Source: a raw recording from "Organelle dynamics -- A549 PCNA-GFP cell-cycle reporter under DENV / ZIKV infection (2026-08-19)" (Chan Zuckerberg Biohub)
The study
Live A549 human lung adenocarcinoma cells, endogenously tagged with PCNA-GFP, are left uninfected or infected with Dengue or Zika virus at MOI 5 and imaged in 3D on the mantis label-free and light-sheet microscope. 70,000 cells were seeded per well.

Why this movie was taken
It is one of 25 fields of the uninfected control well (B2), for comparison with the Dengue (B3) and Zika (B4) wells; it was not chosen for what it shows and may be uneventful. Left: PCNA-GFP fluorescence (white), a reporter of DNA replication foci and so of S phase. Right: label-free phase of the same field, one plane. No channel reports infection, and the machine-predicted channels are not shown. 67 frames, 30 min apart, from 5 to 38 h after the other wells were infected; 0.227 µm per pixel. The fluorescence is a projection that may not span the cells' whole depth, reduced in size, at gamma 0.55 and fixed contrast; the brightest parts can saturate. Bleaching, drift and focus are uncorrected. Fields of one well can overlap, so they are not independent replicates.

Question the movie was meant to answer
How do PCNA signal, cell-cycle state and cell appearance behave over time in cells without virus?

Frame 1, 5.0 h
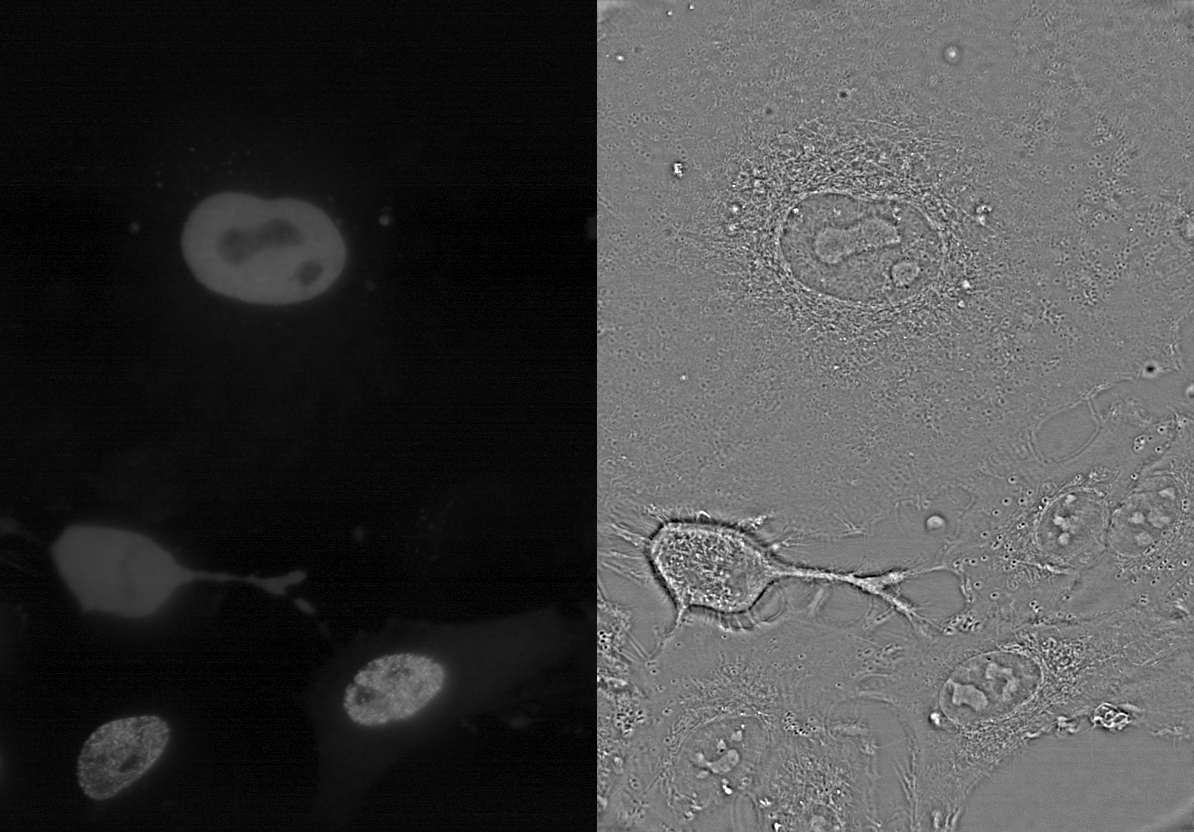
These A549 cells carry GFP on their own PCNA, the ring-shaped clamp that encircles DNA and holds polymerases at replication forks. PCNA is known to be spread evenly through the nucleus in G1 and G2, to gather into foci in S phase, and to mix with the cytoplasm once the nuclear envelope breaks down in mitosis. This uninfected well shows how those states follow one another without virus, as a baseline for the Dengue and Zika wells.

The cells are out of step with each other. Two nuclei at the bottom are replicating DNA: PCNA sits in many fine foci across the nucleoplasm, a pattern typical of early to mid S phase. The very large, flat cell above them is not visibly replicating; its PCNA is smooth and excluded only from nucleoli, which match the dense bodies in phase. That suggests G2 or G1, and the size of its nucleus hints at polyploidy. Two adjacent nuclei show clear nucleoli in phase but almost no PCNA, probably because they are in G1 or quiescent, although low expression of the tag is possible.

One cell has contracted, leaving retraction fibres and a branched process, and its PCNA fills the whole cell with only a faint darker band inside. Mitosis would explain this, the band being chromosomes, but stressed retraction is not excluded; later frames should tell.

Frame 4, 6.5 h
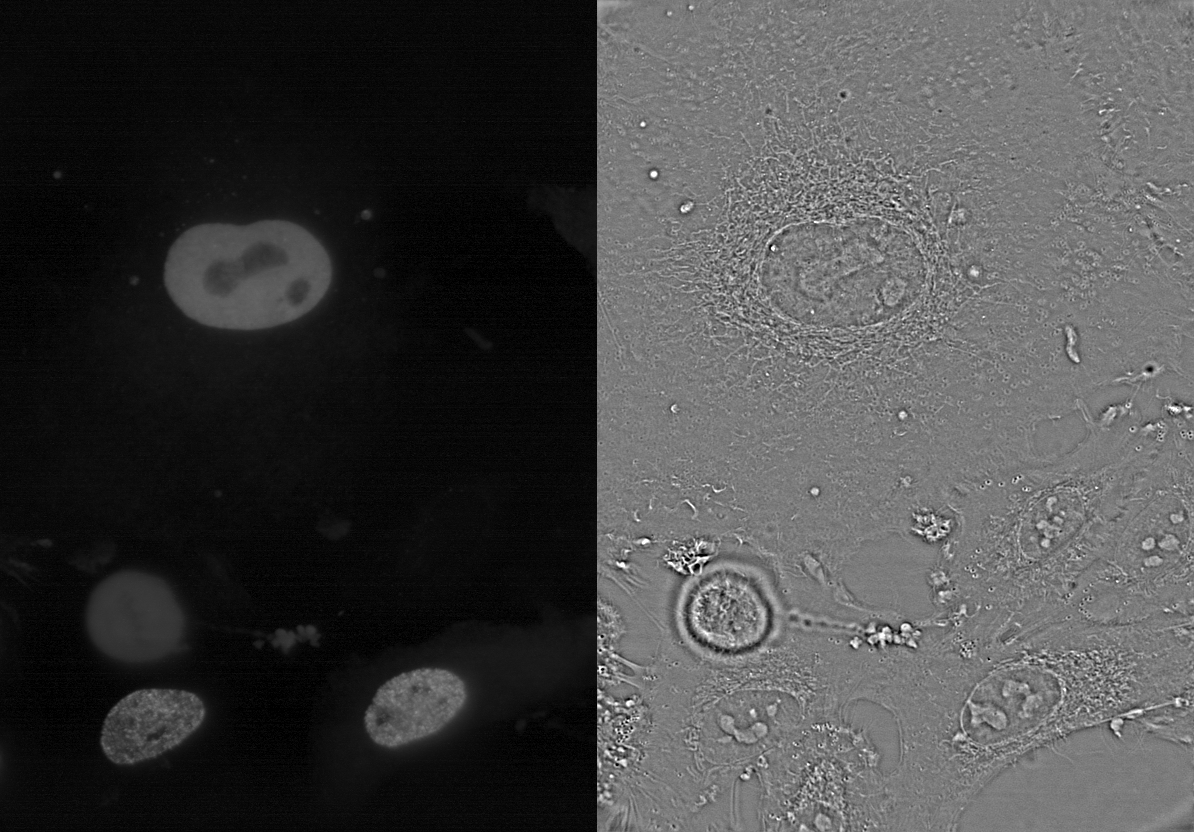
The contracted cell is in mitosis, which settles the doubt in the first note. By 5.5 h it has become a sphere, with PCNA spread through the whole cell except for a thin dark band across the middle. This fits a metaphase plate seen edge-on: nuclear envelope breakdown lets PCNA mix with the cytoplasm, while condensed chromosomes exclude it. Cortical actomyosin tension and internal pressure probably drive the rounding, as in other dividing cells. The branched process thins into a beaded strand with PCNA-containing swellings, so some cytoplasm was left in the tail as the body withdrew.

The band is still single at 6.5 h. At least an hour without visible anaphase is rather long, perhaps because the spindle checkpoint is still unsatisfied, but an arrest cannot yet be called.

The two S-phase nuclei keep their fine PCNA foci, as expected for a process lasting hours. The giant nucleus remains smooth, with no sign of replication or mitotic entry.

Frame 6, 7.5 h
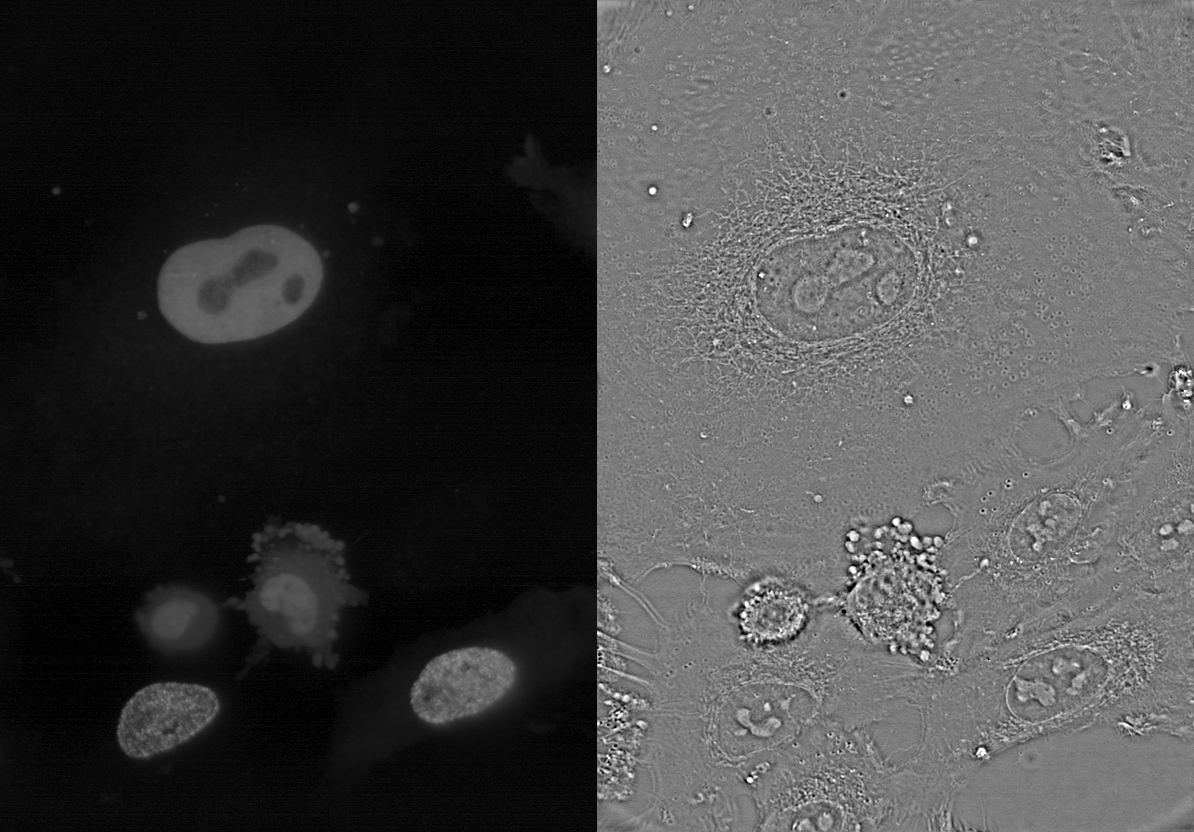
The mitotic cell has divided, so its long metaphase was a delay and not an arrest. Anaphase and furrowing both fell between 6.5 and 7.0 h: by 7.0 h two daughters lie side by side, with PCNA still spread almost evenly through each. By 7.5 h PCNA is concentrated in a nucleus in each daughter, showing that the nuclear envelopes have resealed and import through the pores has resumed. The surrounding cytoplasm still holds PCNA, so import is probably incomplete. The smooth signal without foci fits early G1.

A thin strand still joins the daughters, probably the midbody bridge awaiting abscission. Both surfaces bleb, as is common when cortical contractility outlasts cytokinesis. One daughter is already flattening, and its nucleus looks larger and indented; the other remains round, so re-adhesion is uneven. The beaded tail is gone, perhaps reabsorbed by the daughter now on that side.

Both S-phase nuclei keep their foci, and the giant nucleus stays smooth.

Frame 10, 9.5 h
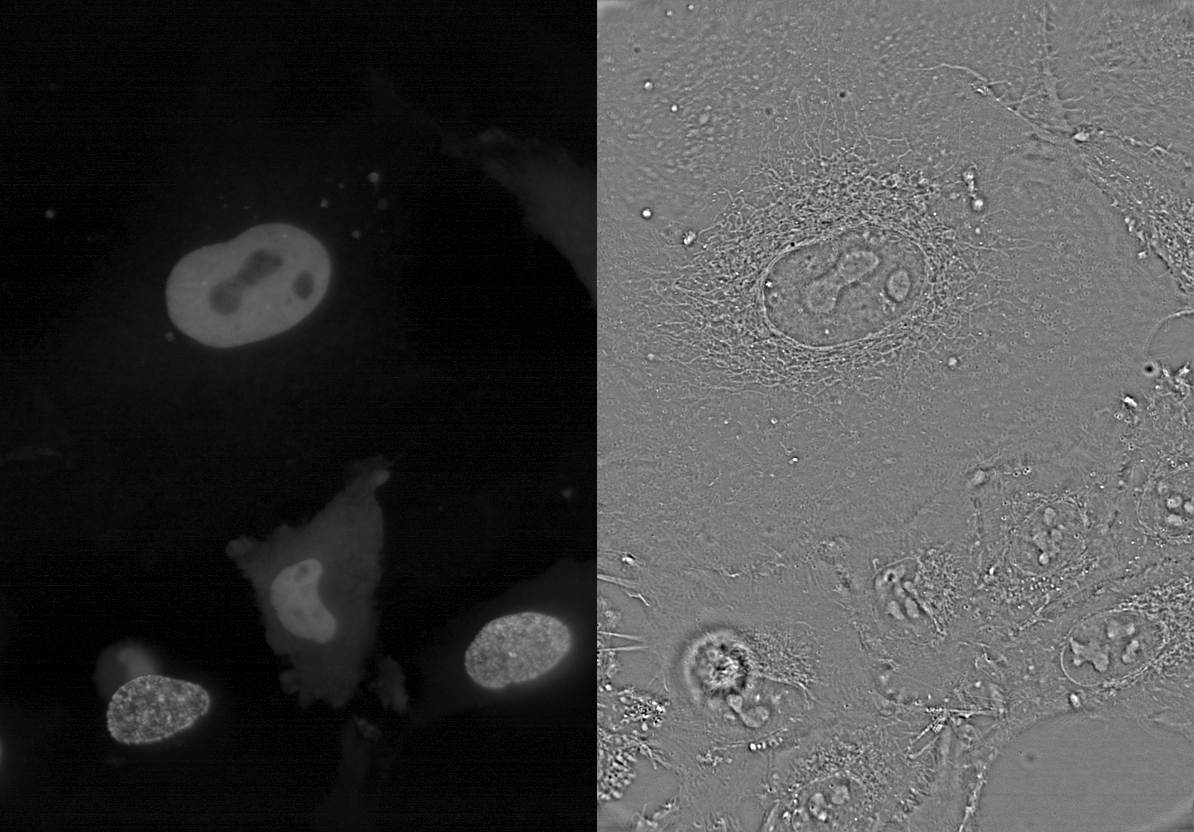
The larger daughter is re-establishing its interphase form, while its sister lags. Blebbing gives way to thin, ruffled protrusions by 8.0 h, probably as actin polymerisation and new adhesions replace cortical contraction. A long arm reaches toward the neighbouring S-phase cell, then withdraws by 9.5 h. The nucleus stays kidney-shaped, its hollow facing the main cytoplasm, where the centrosome and Golgi may sit; nucleoli are now distinct in phase. PCNA remains substantial in the cytoplasm, so incomplete import alone looks less likely than I suggested; little chromatin binding in early G1 may contribute, and the display gamma exaggerates the faint pool.

The intercellular bridge lengthens through 9.0 h and is no longer visible at 9.5 h, suggesting abscission or rupture roughly 2–3 h after anaphase. The sister stays round and now overlaps a replicating cell.

Both replicating nuclei keep foci, which look somewhat coarser, perhaps reflecting progress through S phase. The giant nucleus still lacks replication foci, although two or three small PCNA puncta have become visible in it; another PCNA-positive cell advances along its cell's margin.

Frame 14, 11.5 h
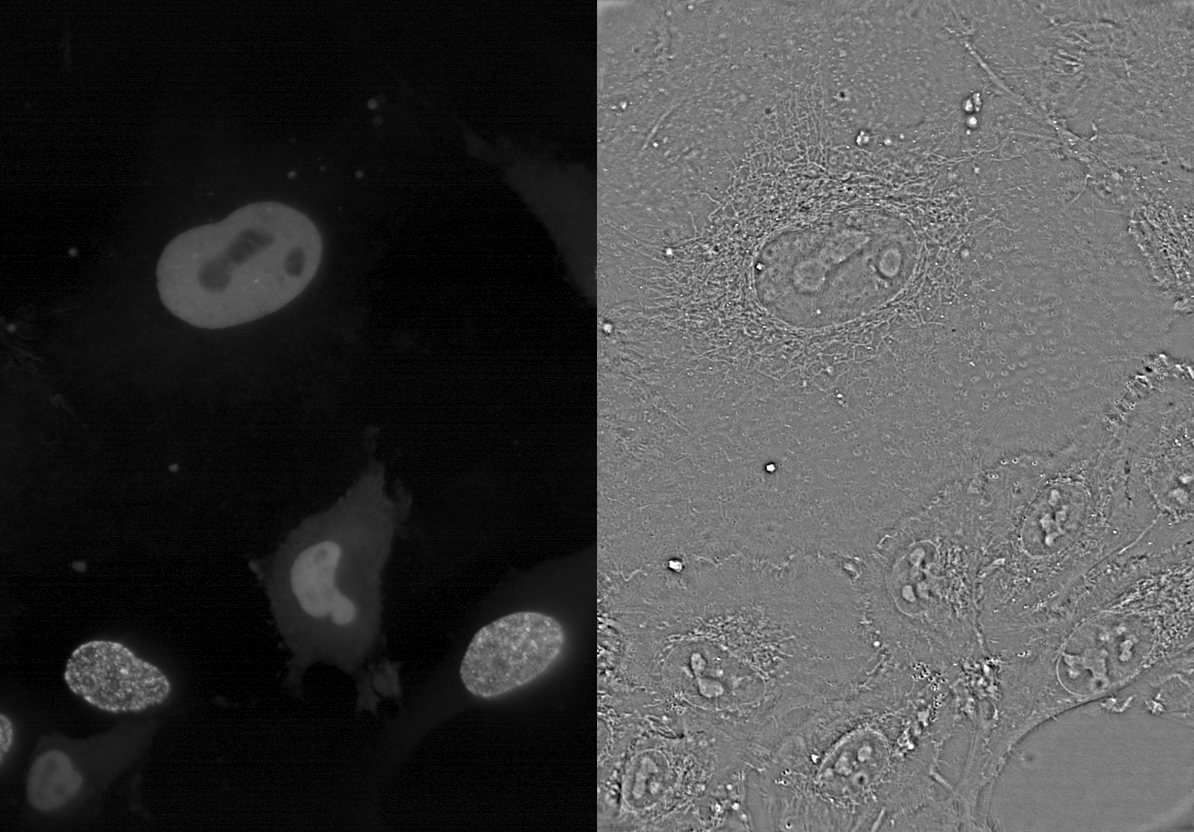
The second daughter finally re-enters interphase shape, about four hours after anaphase. Still spherical through 10.5 h, it shifts from overlapping the replicating cell to its other side. By 11.0 h it is flattening, with a round nucleus and a central nucleolus excluding PCNA. By 11.5 h it is spread, with an arm of cytoplasm extending under its neighbour. Its lag may simply reflect where it sat: perched on another cell, it probably had little free substrate for integrin adhesion until it slipped off. Neither daughter shows PCNA foci, as expected in G1. The larger one holds its position while its edge ruffles, and its nucleus becomes more deeply notched.

In both replicating nuclei PCNA foci grow brighter and more clumped, with many lining the nuclear rim in the one nearest the second daughter. That supports movement toward mid S phase, when peripheral heterochromatin is known to replicate. A third nucleus with foci enters at the field edge. The giant nucleus remains largely smooth.

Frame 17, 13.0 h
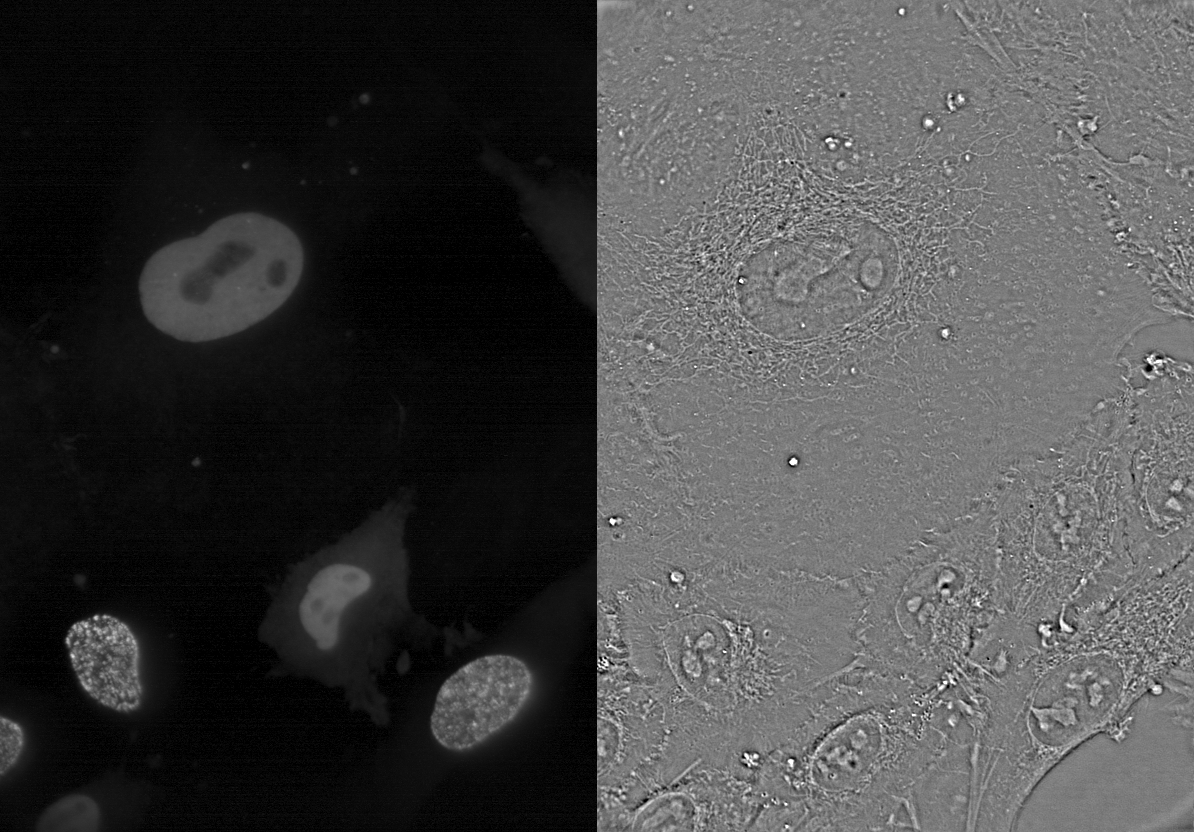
The larger daughter is moving through G1 without yet starting to replicate: about six hours after anaphase, its PCNA is still smooth and nucleoli remain dark gaps. Its edge extends arms in turn toward the giant cell and then the nearby S-phase cell, while the body barely advances, so its protrusions are probably exploring without stable polarity. The bulb at one end of its nucleus merges into a smoother crescent, which suggests a deformable lamina still adjusting to forces from the cytoskeleton. Its sister sends an arm beneath its neighbours at 12.0 h, then moves toward the field edge.

Both S-phase nuclei keep bright foci, so each has been replicating for at least eight hours; neither shows the few large foci typical of late S. One reshapes into an upright bean, foci still along its rim.

Nuclei nearly lacking PCNA remain so. Since the early-G1 daughters are clearly labelled, G1 alone, offered in my first note, explains them poorly; quiescence or weak or absent tagging is likelier.

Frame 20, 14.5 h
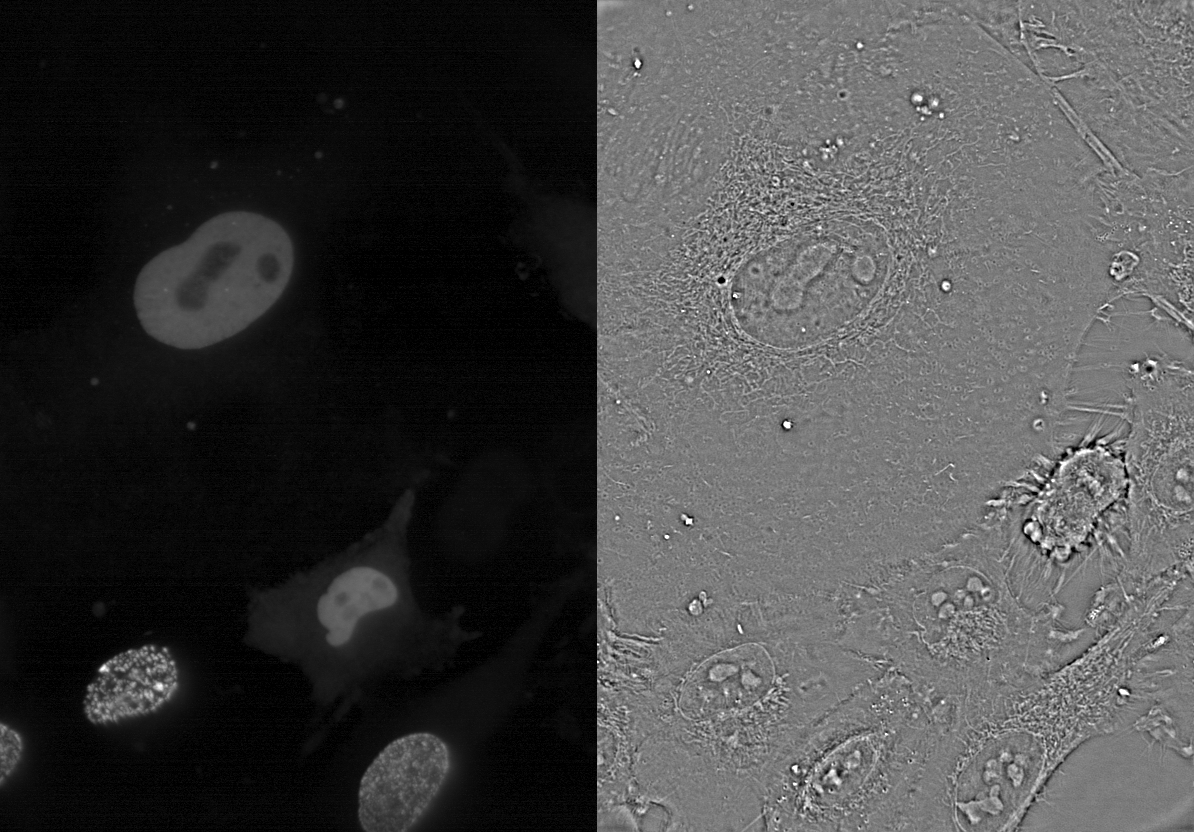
A cell almost lacking PCNA signal is probably entering mitosis. It lies between the giant cell and the neighbour at the field edge. At 13.5 h phase still shows its nucleoli; by 14.0 h they and the nuclear outline have become indistinct while the cell remains spread, and by 14.5 h it has contracted into a rough, dense body with retraction fibres. Nucleolar disassembly before rounding fits prophase to prometaphase better than dying or stressed retraction, but a plate or division must confirm it. Its fluorescence is only a faint, diffuse patch. If it divides, quiescence cannot explain its low PCNA signal, leaving weak or absent tagging as the likelier cause.

The S-phase nucleus on the far side of the larger daughter now has a few larger, brighter foci among many small ones, suggesting a move from mid toward late S. The other replicating nucleus keeps finer, dimmer foci. The larger daughter's PCNA stays smooth about 7.5 h after anaphase, so no S-phase entry is visible.

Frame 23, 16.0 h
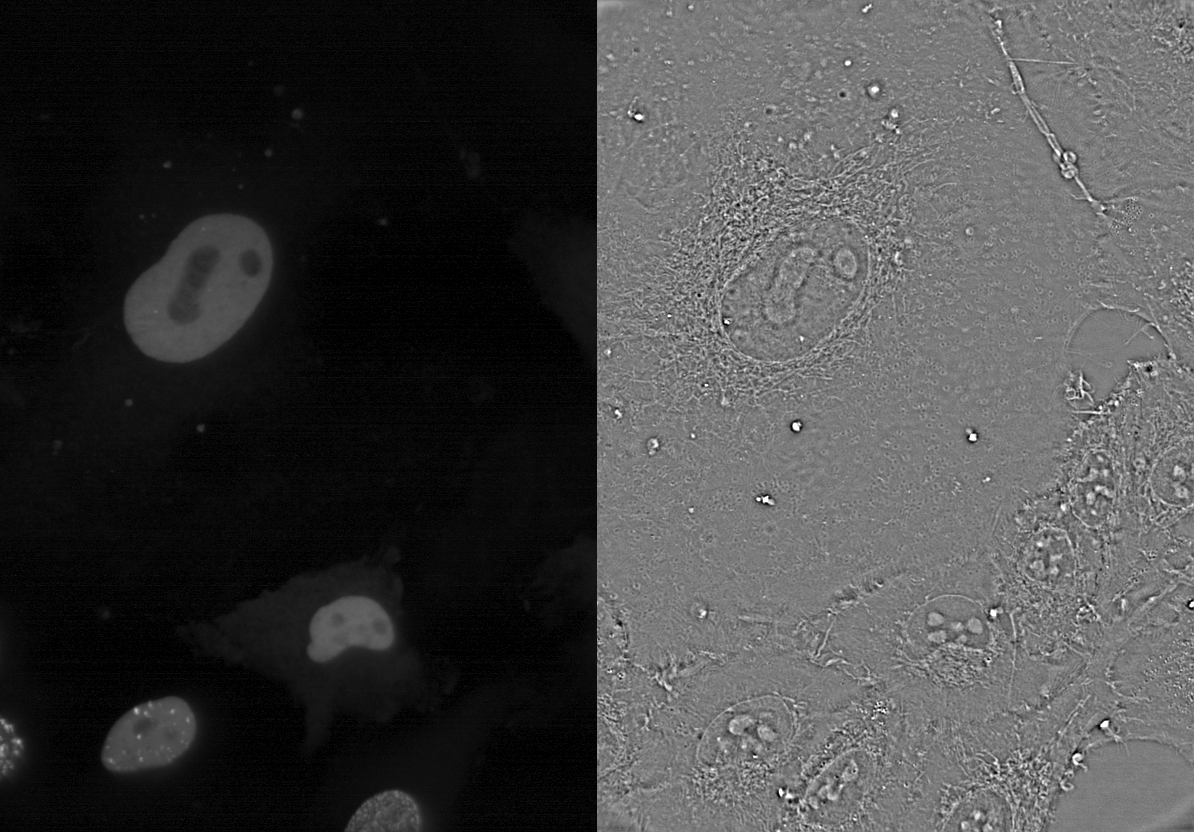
The S-phase nucleus beside the larger daughter is finishing replication. Through 15.5 h nearly all its PCNA is bound in dense, clumped foci, leaving the nucleoplasm dark. By 16.0 h only a few small foci remain, while smooth nucleoplasmic signal has risen and a nucleolus stands out as a gap. Loss of foci with a rise in the diffuse pool points to PCNA coming off DNA rather than bleaching or defocus. As known from other work, the ATAD5 complex unloads clamps when forks finish; the remaining foci are probably the last regions replicating before G2. This nucleus had foci for at least 10.5 h. The other replicating nucleus keeps fine foci.

The PCNA-poor cell has divided: two adjoining bodies at 15.0 h become two spread cells with small nuclei and re-formed nucleoli by 15.5 h. That confirms mitosis and rules out quiescence for this cell, favouring weak or absent tagging.

The larger daughter remains without foci about 9 h after anaphase.

